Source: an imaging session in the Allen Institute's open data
# A still picture grows stronger for a quarter of the neurons in a running mouse's visual cortex

A picture that stays still is expected to fade from the visual system. In this mouse, a quarter of the neurons recorded in primary visual cortex did the opposite. When their favoured pattern of stripes appeared, their average signal gave a short burst, fell back, and then climbed for about six seconds to three times its level at one second. It stayed there until the pattern went away.

The same patch of cortex carried two messages in turn. In the first second it reported which switch between pictures had just occurred. Over the following seconds it settled into a report of the picture itself. When the mouse slowed down, that report sometimes flipped to the opposite pattern although the screen had not changed, probably because the eyes had moved.

## The circuit and the experiment

Primary visual cortex (V1) receives the retinal image by way of the thalamus, chiefly in layer 4, and reworks it in the layers above and below. Many of its neurons prefer edges of one orientation. Some, called simple cells, also need the light and dark parts to fall in particular places. Others, called complex cells, tolerate a shift.

This Allen Institute session followed 3,600 neurons for 45 minutes in one adult female mouse, head-fixed on a running disc. They lay in eight planes through a column of V1 400 µm wide, at nominal depths of 38 to 338 µm, each imaged 9.5 times a second. Excitatory and inhibitory cells alike carried the calcium indicator jGCaMP8s, targeted to the cell body, and the two cannot be told apart here. Activity is given as the percentage rise in fluorescence above baseline (ΔF/F).

The mouse was at the opening stage of a change-detection task, which uses stationary, full-screen gratings (Groblewski and colleagues, Frontiers in Behavioral Neuroscience, 2020). For 30 minutes one grating replaced another every 5 to 12 seconds, without a gap. Each of the 242 switches turned the stripes by 90° and released a free drop of water. Five minutes of grey screen came before and after, and a short film, repeated ten times, ended the session.

There were four gratings, two vertical and two horizontal. The two of each orientation, called partners here, differed by a half turn. I take this to mean that black and white were exchanged, and that the 0° and 180° pair was the vertical one. Both readings fit the responses, but the images themselves were not available.

The mouse ran for 98% of the grating period, at a median of 50 cm/s, and covered about 1.25 km in the session. It showed no sign of collecting the water: only one of the 242 drops was followed within a second by a registered lick, though a poorly placed sensor could have missed some. This is the cortex of a very active animal that was not yet performing the task.

## Four groups of cells hold four pictures

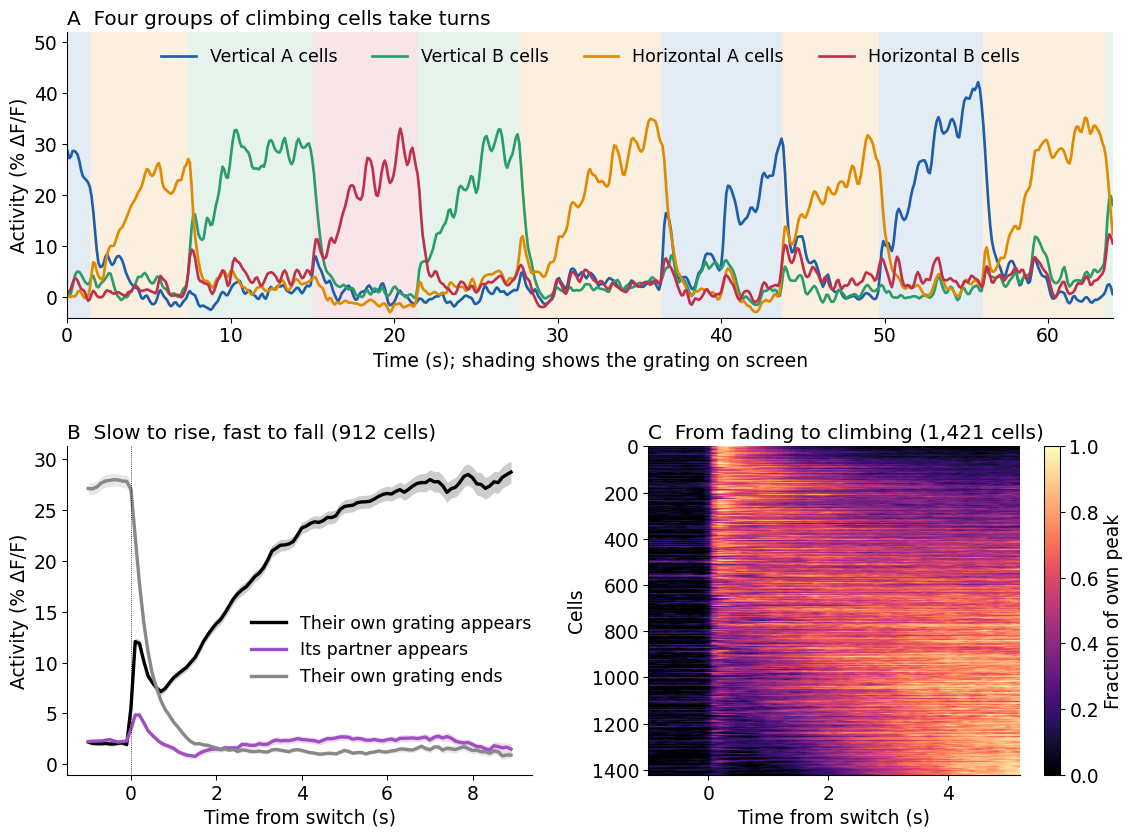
*A: about one minute of activity in the climbing cells, grouped by favoured grating. B: their average time course. C: cells driven by a grating over its first five seconds, ordered from fading to climbing. B and C show trials that were not used to choose or order the cells.*

Four to five seconds after a switch, the activity of 79% of neurons still depended on which grating was showing, against 0.1% with the gratings shuffled. In 1,552 neurons, or 43%, the late response was also substantial, at least five percentage points above their level on the grey screen. These holding cells formed four groups of similar size, 369 to 427 cells each, largely intermingled in the tissue. Their names and colours in the figure follow the grating they favoured.

Orientation alone did not satisfy them. On separate trials they averaged 22% for their own grating, 2.5% for its partner and 2.0% for the other orientation. The grey screen gave 3.3%. In 88% of holding cells, the partner evoked less than half of the preferred response. The population identified the grating correctly on 99% of trials, yet its average activity was only 4.5%, against 3.3% on grey. A picture mostly changed which cells were active.

The likely basis is the simple-cell arrangement, in which exchanging black and white turns a good stimulus into a bad one. Some cells may simply prefer light or dark at one spot, which four gratings cannot rule out. Either way, such selectivity suggests that the running mouse held its gaze in much the same place for most of half an hour.

## A quarter of the cells climb for seconds

Of the holding cells, 912 grew stronger as their grating stayed on. On average they burst briefly, dipped to 7% at 0.7 seconds, and then rose, although only about four in ten had a clear burst of their own. They averaged 9% around one second, 24% at four to five seconds and 27% at six to seven, where they levelled off. They were halfway up at 2.6 seconds. The climb appeared on 116 of 119 test trials and for all four gratings.

Climbers were one end of a continuum. Among 1,421 cells chosen for their response over the whole first five seconds, without favouring early or late activity, 40% climbed significantly and 18% faded. Taken together, such cells rose only modestly, from 17% around one second to 21% at four to five.

A sluggish indicator cannot easily explain the climb, because the climbers lost half their signal within 0.3 seconds when their grating ended. Their estimated firing also rose, though only about twofold and never clearly beyond the peak of the opening burst, so fluorescence may exaggerate the size of the climb. The rise was about twenty times larger in the cell bodies than in the surrounding tissue. It was intact on 40 trials of fast, steady running, going from 9% to 26%.

The climb resembles anticipation of the next drop of water, but it is unlikely to be that. It was fully formed over the session's first five switches, from 11% to 28%. It was also largely confined to cells whose own grating was showing, although every grating led to water.

Other work offers two precedents. Many pyramidal cells in mouse V1 gain strength during a sustained drifting grating, and whether a cell strengthens or weakens reflects the balance of its input from two kinds of inhibitory neuron, parvalbumin and somatostatin cells (Heintz and colleagues, Nature Communications, 2022). Ramps also occur between brief stimuli in higher visual areas of naive mice, where they appear to be recovery from the last stimulus (Science Advances, 2026; PMC13496207).

My guess is that each switch recruits inhibition that takes seconds to relax, gradually uncovering a steady visual drive. In keeping with this, even cells with no strong response to any grating or switch sank, from 2.7% before a switch to 1.6% at about 1.5 seconds. One observation complicates the idea. The very first grating, which followed grey, drove its climbing cells to 21% at once and only to 23% later. This hints that the slow start requires a preceding pattern, but it is a single trial, on which the mouse also braked to a brief halt.

## The opening burst reports the switch

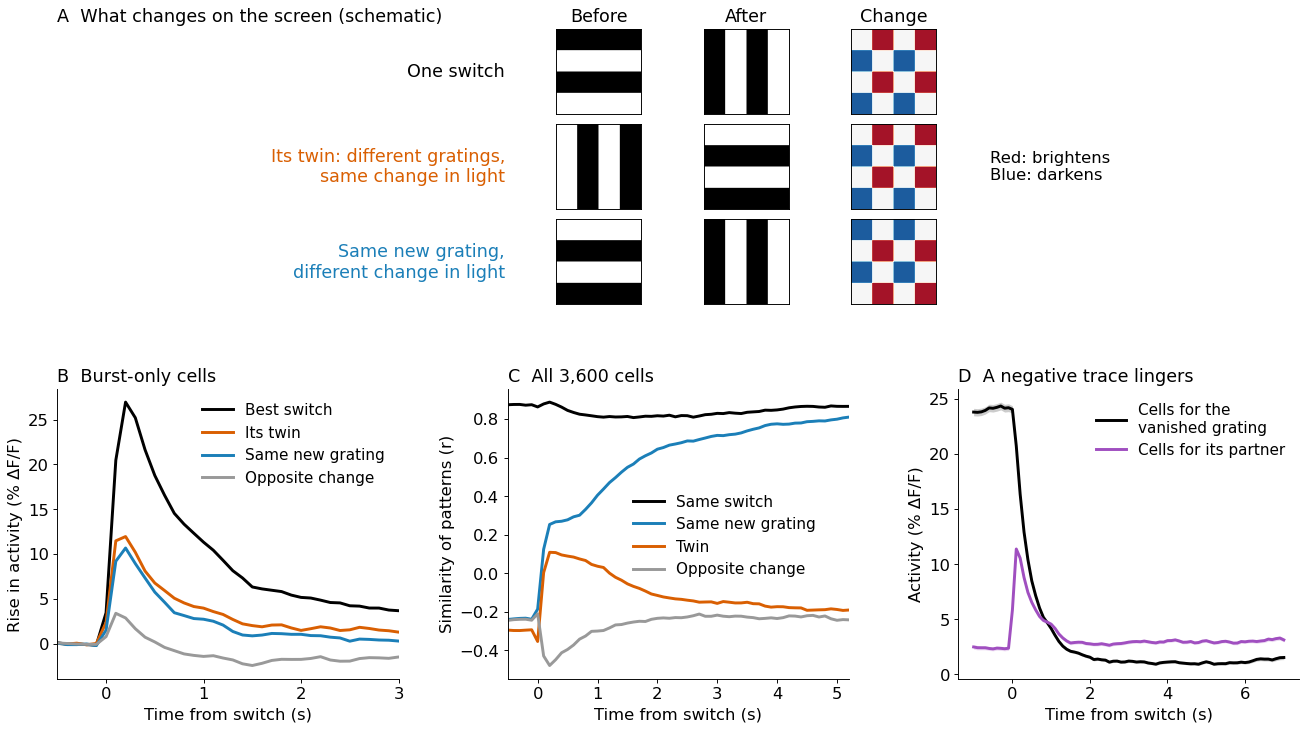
*A: the assumed geometry of the switches. B: cells that burst but do not hold. C: how closely the population pattern for one switch resembles that for another; unrelated switches fall near −0.2. D: holding cells after a grating disappears.*

The population began to respond about 50 milliseconds after a switch, before the water was released. In all, 37% of cells gave a clear burst to at least one of the eight possible switches, and 536 of these burst without holding.

The design contains a natural experiment. Replacing horizontal stripes with vertical ones brightens some squares of the screen and darkens others. Each switch has a twin, which starts and ends on different gratings and turns between the orientations in the opposite order, but brightens and darkens exactly the same squares. A cell that reports the new picture should ignore the twin. A cell that reports local change should treat the two alike.

The burst-only cells fell in between. They rose by 24 percentage points for their best switch and by 10 for its twin. A switch that ended on the very same grating, but came from the other predecessor, gave 9. A switch with the same orientations as the best one, but with brightening and darkening reversed, gave only 2. Sharing the change in light was worth about as much as sharing the picture.

Across the population, two routes to the same grating at first produced quite different patterns, correlating at about 0.25, whereas repeats of one switch correlated at about 0.9. The two routes then converged, passing 0.6 at two seconds and reaching about 0.8 at five. The resemblance between twins faded within about two seconds.

The burst probably inherits the transient responses of retina and thalamus to local brightening and darkening. It is not a pure subtraction of one image from the other, however. The twin evoked less than half the best response, and the new grating could already be identified from the burst on 97% of trials.

## The vanished picture leaves a faint negative

The convergence was never quite complete. Four to five seconds after a grating had gone, the population still revealed which of the two possible predecessors it had been on 87% of trials. Chance was 50%, and the best of 500 shuffles reached 60%.

The trace had a reversed sign. Cells that favoured the vanished grating sat at 1.1%, while cells that favoured its partner sat at 3.0%, still no higher than on the grey screen. The difference ran this way in 72% of holding cells and after each of the four gratings. Leftover calcium would have produced the opposite result. The partner's cells also gave a burst at the moment the grating vanished, as though its negative had been flashed.

This resembles a negative afterimage. Adaptation at each point of the retinal image is a plausible source, though fatigue of the recently active cortical cells would give the lasting trace the same sign. The trace was small and stayed near two percentage points from three to seven seconds. The climbers were still rising then, so its decay is unlikely to drive at least the later part of the climb.

## Slowing down can swap the two vertical groups

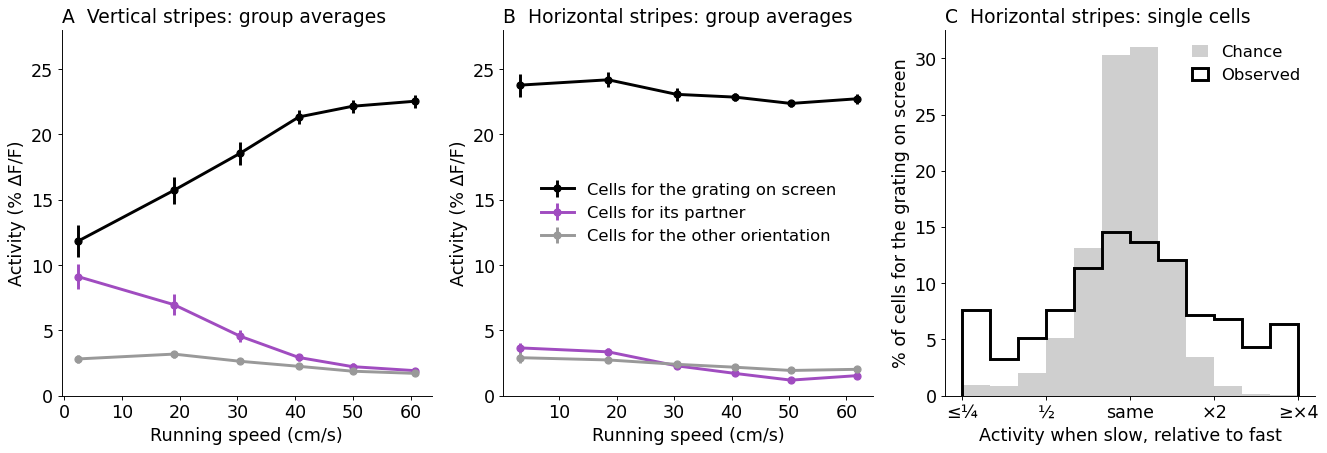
*Holding cells, more than 2.5 seconds into a grating. A and B: average activity against running speed. C: how individual cells holding a horizontal grating changed when the mouse slowed; chance is the spread with the running record shifted in time.*

Running is known to strengthen visual responses in mouse V1, so a pause might be expected to weaken all four groups. Cells holding a horizontal grating kept the same average, 23% when the mouse ran faster than 40 cm/s and 23% when it dropped below 20 cm/s. That average hid large, opposing changes. A third of these cells at least halved or doubled their activity, in about equal numbers, against 5% expected by chance. Each tended to shift the same way when the mouse slowed in front of the grey screen, which points to an effect of running or arousal itself.

Cells holding a vertical grating fell as a group, from 22% to 14%. Meanwhile the cells for its partner, which was not on the screen, rose from 2% to 9%. The wrong group was the more active one for 41% of slow time, against 0.6% of fast time. Such reversals occurred during 20 of 120 vertical presentations and none of 120 horizontal ones. Slow running was scarce, about 35 seconds for each orientation, but the vertical effect far exceeded any obtained by shifting the running record in time.

The simplest explanation for the swap is a sideways movement of the eyes. It would slide vertical stripes across the retina, putting white where black had been, and leave horizontal stripes much as they were. Head-fixed mice do move their eyes mainly horizontally, typically by 10° to 20° (Meyer and colleagues, Current Biology, 2020). As this account predicts, the few cells that accepted either vertical grating kept their response during slowing, at about 18% in both conditions. A general fall in arousal, or movement of the brain, would hardly single out one orientation and exchange its two groups.

The eye movement remains an inference, since no eye or pupil measurements were available. Slowing also lifted the idle groups by one or two points during horizontal gratings. It thus seems to act in two ways, turning individual cells up or down even without a picture and, during vertical stripes, changing what the retina sees.

The cells followed the action and gave no detectable warning of it. The partner's cells rose about a second after braking began. Across 97 slowdowns, no cell changed reliably in the half second before braking, whereas 293 did so afterwards.

## One depth stays closest to the raw image

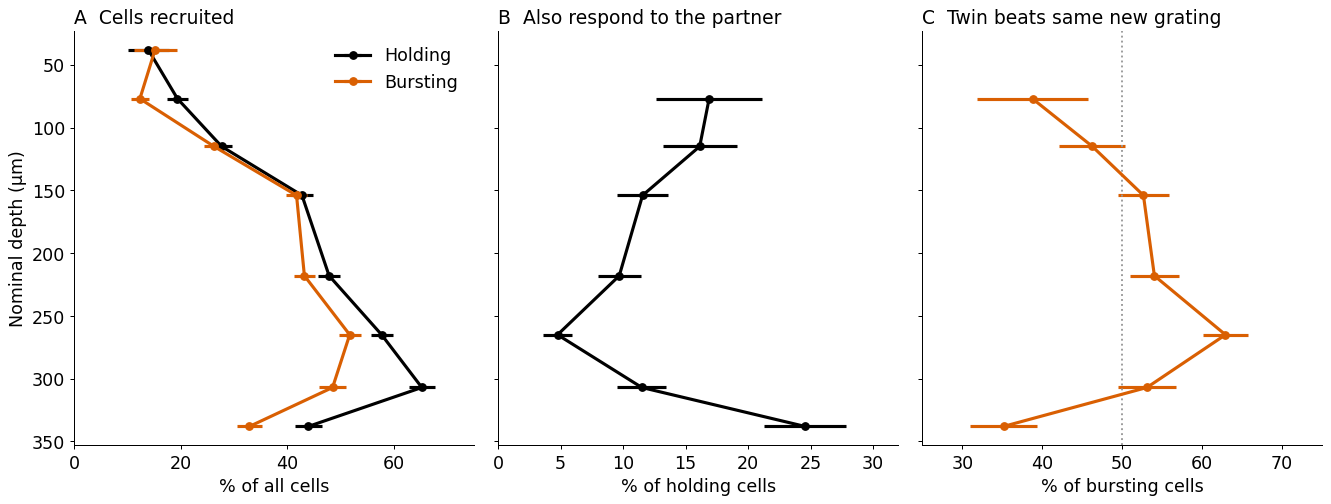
*A: holding and bursting cells at each depth. B: holding cells whose response to the partner is at least half that to their own grating. C: bursting cells that respond more to the twin of their best switch than to the other switch ending on the same grating. The top plane has too few such cells for B and C.*

Holding cells made up 19% of neurons at 77 µm and 65% at 307 µm. The gradient survived among cells with similar noise, at 33% against 67%, although the dip in the deepest plane mostly did not. A rise in responsiveness from layer 2 to layer 4 has been reported before (eNeuro, 2020; PMC7092962). Climbing cells occurred at every depth.

The kind of response also changed. At 265 µm, only 5% of holding cells accepted the partner grating, and 63% of bursting cells favoured the twin over the switch that shared their new grating. These neurons were the most closely tied to local light and dark. Only 73 µm deeper, 25% accepted the partner and just 35% favoured the twin. The upper planes also leaned towards tolerance, with 16 to 17% accepting the partner.

Cell bodies were 10 to 11 µm across in every plane from 77 to 265 µm, and about 13 µm in the deepest. My guess is that 265 µm lies in thalamus-fed layer 4 and the deepest plane at the top of layer 5, where pooled inputs would yield more tolerant cells. The nominal depths are shallow for those layers, and no anatomy confirms the assignment.

## The burst habituates more than the held picture

The average burst halved, from 6.0 percentage points over the first 20 switches to 3.0 over the last 80. Most of the loss came in the first five minutes, with a time constant of about 14 switches, and it appeared at every depth. The selective responses lost less. Burst-only cells lost 27% of their response to their best switch, and holding cells lost 19% of their late response. The late pattern across cells correlated at 0.90 between the first and last thirds of the grating period.

The animal's reaction changed too. Over the first 20 switches it braked by 8 cm/s within a second. In the last third it no longer braked, and instead sped up by 5 cm/s one to two seconds after a switch. The burst declined just as much when only switches during fast running were counted. The focus drifted by at most 1.5 µm, and overall brightness by less than 3%.

The tissue had not become unresponsive. The closing film drove repeatable responses in 90% of cells, including 85% of those that neither held nor burst for gratings. A plausible reading is that the first switches carried an extra, broadly shared alerting signal that wore off, leaving the visual report largely intact. Ordinary sensory adaptation could also contribute, and the water valve, presumably audible, opened at every switch.

## What this session suggests

In this one mouse, V1 kept a detailed report of a still image for as long as the image lasted, and many of the cells that carried it needed seconds to reach their steady level after one picture replaced another. Whether the climb needs a preceding picture or a running animal, and whether it survives once the mouse learns that switches bring water, are questions this session cannot answer.

